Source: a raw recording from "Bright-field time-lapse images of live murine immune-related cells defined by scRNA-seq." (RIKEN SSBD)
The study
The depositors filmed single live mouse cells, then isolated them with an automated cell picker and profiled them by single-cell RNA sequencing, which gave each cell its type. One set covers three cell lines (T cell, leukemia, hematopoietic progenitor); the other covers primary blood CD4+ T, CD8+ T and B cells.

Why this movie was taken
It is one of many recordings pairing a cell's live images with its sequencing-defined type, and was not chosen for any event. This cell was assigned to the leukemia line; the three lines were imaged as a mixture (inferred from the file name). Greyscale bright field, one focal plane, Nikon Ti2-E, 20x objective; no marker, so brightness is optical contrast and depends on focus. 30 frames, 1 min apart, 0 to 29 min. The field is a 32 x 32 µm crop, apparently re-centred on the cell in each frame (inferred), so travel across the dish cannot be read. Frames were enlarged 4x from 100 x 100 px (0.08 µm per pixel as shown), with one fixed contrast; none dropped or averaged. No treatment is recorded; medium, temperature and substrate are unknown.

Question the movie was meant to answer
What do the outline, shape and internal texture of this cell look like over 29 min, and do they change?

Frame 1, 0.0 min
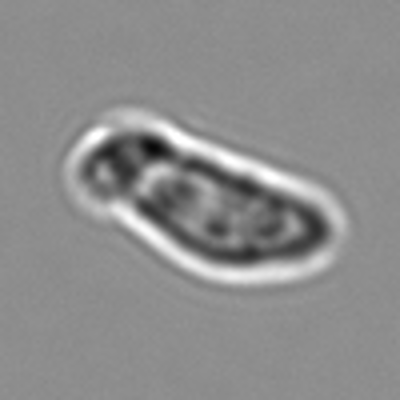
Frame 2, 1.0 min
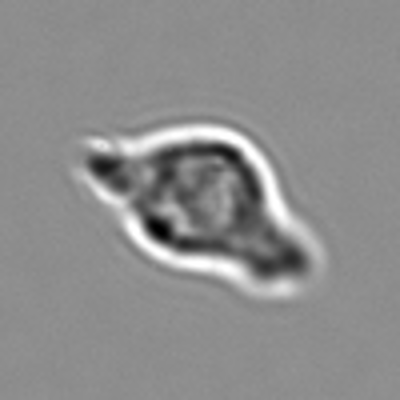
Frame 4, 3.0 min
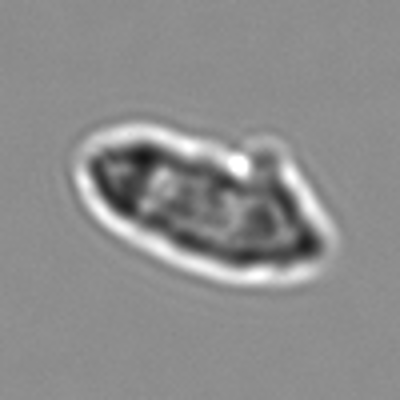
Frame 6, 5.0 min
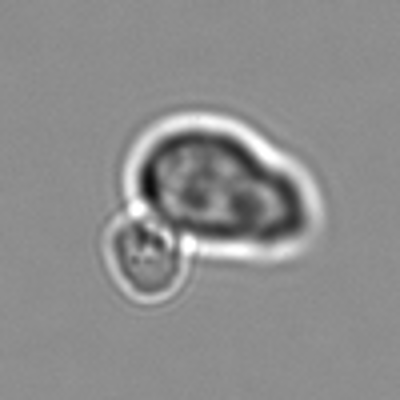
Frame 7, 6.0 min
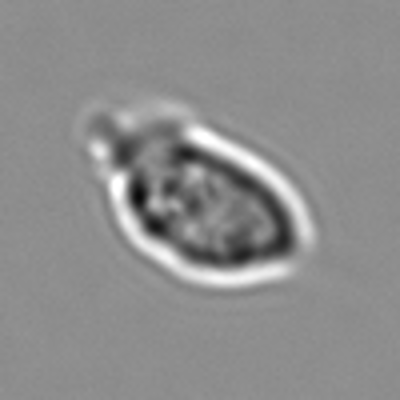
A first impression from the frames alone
Possible front-rear reversal in the first six minutes. Seen: the dense knob (0 min), dark pointed tip (1 min) and very dark 3 µm ball (2 min) are all at one end. The broken granular edge (2 min) and pale bleb-like knob (3 min) are toward the other. From 4 min the pattern swaps: the thin margin, large bulge and ragged cap arise on the former knob side, while the other end becomes smooth, gains a streak at 6 min and later forms the knobs. Known: amoeboid cells can exchange front and rear when contractility relocates. Inference: the rear may have switched ends at about 3-4 min, so the later axis would be newly established rather than pre-existing. The notes drop the early uropod reading without considering a swap. An end-over-end turn of the cell, or cortical activity that was not yet polarised, could look the same.

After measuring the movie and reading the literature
No front-rear swap: same end trails throughout
A leukemia cell that seemed to swap its front and back in the first minutes was already moving toward its busy left end before the supposed swap, and the same steady right end lay behind overall.

The test against my own reading first: 10 of 29 one-minute steps go toward the supposed rear, two of them early (1.9 um at 1-2 min, 1.6 um at 4-5 min), and the streak is not visible before frame 7. So the early axis may have been less settled than later. A reporter test of front and rear, and sampling finer than 1 min, could not be run.

Migrating white blood cells usually have an active front and a compact rear (the uropod). The first reader proposed that this leukemia cell exchanged the two at 3-4 min, because a dark knob sat on the left early and a streak trailed on the right later. The shapes are real. The exchange is not supported in this one cell.

The claim's own refutation test, direction of travel, turned out to be possible. The crop follows the cell, but a faint background pattern slides past it. Registering that pattern with the cell masked gives well-separated peaks in 29 of 29 steps, and two-minute shifts equal the sum of one-minute shifts in 27 of 27 (a separate search agrees). The cell moved 6.9 um left and 2.4 um up before 4 min, and a further 17.4 um left and 11.7 um up by 14 min. It was heading toward the knob end before the supposed swap and after it.

The shape agrees. The lower-right end changes less than the upper-left in 28 of 29 frame pairs (0.89 against 0.62), including all four before the swap. Scanning all directions without choosing an axis puts the steadiest end at 340 degrees early and 320 degrees later. Rotating the first four frames artificially flips the result, so a swap would have been seen. Exceptions: one pair reverses, a deeper patch narrows two early margins to 0.06, and early left caps can look smooth.

In 3 of 3 other leukemia movies net travel is also away from the steady pole. One, plate3_8, keeps a dark ball on that pole, which explains the first reader's suspicion; here the ball lasts one frame and sits on the leading side.

Could processing have produced this? Re-centring hides travel but cannot create an end difference. The background may belong to the dish or to the camera; if to the camera, stage repositioning errors would add to single steps, and centroid shifts from shape change add noise. Neither should give a consistent net direction opposite the steady pole in 4 of 4 cells. Focus may deepen the ball's darkness.

Seen: shapes, steadiness, net direction. Untested: contractility and the knob's identity. The record discusses none of this. The nearest opened paper, PMC2808253, already describes stable uropods and transient bleb-like or uropod-like protrusions in T cells; what remains new is only another example.

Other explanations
A. True front-rear reversal at 3-4 min. For: frame 3 resembles plate3_8; streak first appears at 6 min. Against: travel is up-left already in 0-4 min, and the ball sits on the leading, unstable end for one frame. About 2%.
B. End-over-end turn. For: 1 min sampling could miss a fast full turn. Against: lower-right cap matches the next lower-right cap (0.81-0.96) better than the next upper-left cap (0.59-0.88), 7/7. About 1%.
C. Axis not yet settled early. For: scattered early activity, early back-steps, no streak, early upper-left caps sometimes smooth. Against: steadiness asymmetry is already full (0.92 against 0.63 in pairs 1-6) and net travel already has its later direction. About 5%.
D. Optical artefact. Focus may explain the ball's darkness but not the bulging outline; similar dark spots recur.

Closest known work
PMC2808253 (opened, passages), nearest: in T cells a stable uropod keeps migration persistent; after nocodazole, transient uropod-like protrusions and blebs appear and cells turn often. There, marker absence showed that blebs were not small uropods. Same: steady rear versus transient blebs that resemble it. Differs: human T-cell line, drug, markers. Left as new: only this example in an untreated mouse leukemia cell.
PMC8595366 (opened, passages): optogenetically induced reversals in HL60 cells; strongly polarised rears resist. Same: the event proposed here. Differs: induced, in channels; none is found here.
PMC9763939 (opened, passages): confined human leukemic B-cell lines with uropods. Same: leukemic amoeboid shape. Differs: human, confined.
PMC7010256 (abstract only): CLL cells polarise spontaneously.

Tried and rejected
Fine-texture direction as a front marker: R 0.74 and 0.68 in plates 3_11 and 3_8 but 0.50 in 14_73 and 0.80 in a mostly round progenitor cell, so not relied on (first version crashed). Dark-spot depth as a uropod marker: not specific. Cap look-alike as identity proof: smooth caps resemble each other generically, so weak. My first view that travel cannot be read was wrong: background registration recovers it. In the 2 progenitor movies its closure is poorer (2/3 and 12/15 testable), so those tracks are not used.

